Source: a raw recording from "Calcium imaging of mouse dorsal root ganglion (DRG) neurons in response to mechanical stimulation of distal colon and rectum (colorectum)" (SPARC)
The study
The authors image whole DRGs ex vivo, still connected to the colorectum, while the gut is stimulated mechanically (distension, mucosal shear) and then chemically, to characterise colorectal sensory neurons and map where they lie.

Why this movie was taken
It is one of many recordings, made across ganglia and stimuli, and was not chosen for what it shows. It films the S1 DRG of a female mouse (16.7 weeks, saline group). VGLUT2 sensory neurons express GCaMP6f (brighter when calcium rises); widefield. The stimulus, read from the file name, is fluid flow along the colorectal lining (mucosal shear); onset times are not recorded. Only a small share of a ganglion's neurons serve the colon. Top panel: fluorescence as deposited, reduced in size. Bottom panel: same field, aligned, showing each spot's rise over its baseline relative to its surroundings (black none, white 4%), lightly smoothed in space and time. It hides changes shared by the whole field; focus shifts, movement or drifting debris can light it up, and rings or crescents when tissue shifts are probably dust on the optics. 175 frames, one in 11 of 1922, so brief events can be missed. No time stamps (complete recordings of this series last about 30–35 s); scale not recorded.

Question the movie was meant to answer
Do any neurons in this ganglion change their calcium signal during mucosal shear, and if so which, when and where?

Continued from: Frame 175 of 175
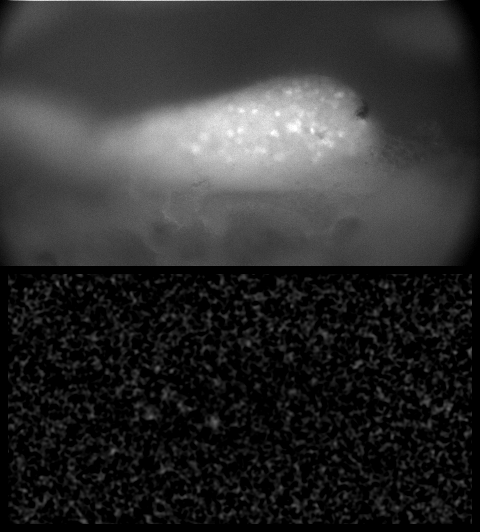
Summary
The S1 ganglion's sensory neurons send one axon branch to the periphery and one to the spinal cord. Spikes from a driven gut ending that invade the soma would let calcium in, brightening GCaMP6f; pumps and buffers then clear it. Times assume a 30–35 s recording.

Apart from weak, brief signals near 3 s, the neurons are quiet for about 4 s. A neuron just beyond the last distinct somata then rises within half a second (frames 23–25), peaks near 4%, and declines over about 5 s with shrinking rebounds until about 12 s. Blurred patches in the taper and near the upper margin rise with it and fade by about 13 s; at other focal depths compact somata lie under them, so most are probably out-of-focus neurons. A second neuron, at the taper-side edge of the visible somata, behaves differently. From about 3 s to the end it gives some 20 brief rises of about 1–3%, on average 1.5 s apart, with one pause of about 3 s near 11 s and its fastest run near 22–24 s (frames 118–128). A blurred neuron farther into the taper stays raised from about 26 s. Most visible somata stay quiet.

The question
Yes, a few neurons change their calcium, all near or in the taper. The best candidate for a shear response is the neuron just beyond the last distinct somata (frames 23–66), with the blurred upper-margin neuron in the taper (frames 24–63). In another shear recording of this ganglion both begin at almost the same point (frame 22), and in two distension recordings both rise with pressure steps, so they are probably colorectal mechanosensors. The second neuron (first faintly at frames 15–17, clearly at 54, 104, 128 and 140) is very probably a real, active cell but not a shear response: it fires irregularly in other recordings too, including before the first distension step in one. The late taper neuron (frames 140–175) is probably real; its drive is unknown. No stimulus trace exists, so the link to flow rests on repetition across recordings. Weak, brief or deep responses could be missed.

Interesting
1. The same cells begin at flow onset, if that is what frame 23 marks, and also follow distension. S1 afferents sensitive to both were absent from a large sample [PMC6513768], so flow may also stretch the gut wall. I am fairly confident of the shared timing, less so of the cause. Recording luminal pressure during flow, and repeating flow in an open, pinned gut that cannot fill, would separate shear from stretch.

2. The second neuron's rises jump up within about 0.2 s, fall by half in about half a second, and are close to the roughly 3% reported for one spike in this kind of preparation [PMC6513768]. They may be single spikes of ongoing firing; confidence is high in the repetition, moderate in that reading. Blocking the nerve with local anaesthetic, as done to unmask ongoing activity in other ganglia [PMC11017743], would show whether the spikes arise in the periphery, and an intracellular electrode would count them.

3. The blurred taper neuron starts late here but at about 8 s in the other shear recording, where it stays up for some 14 s. It could be a slowly adapting afferent with a variable threshold, or one driven by something other than flow; confidence in a real soma is fairly high, in its drive low. Refocusing on it during repeated, timed flow and no-flow trials would decide.

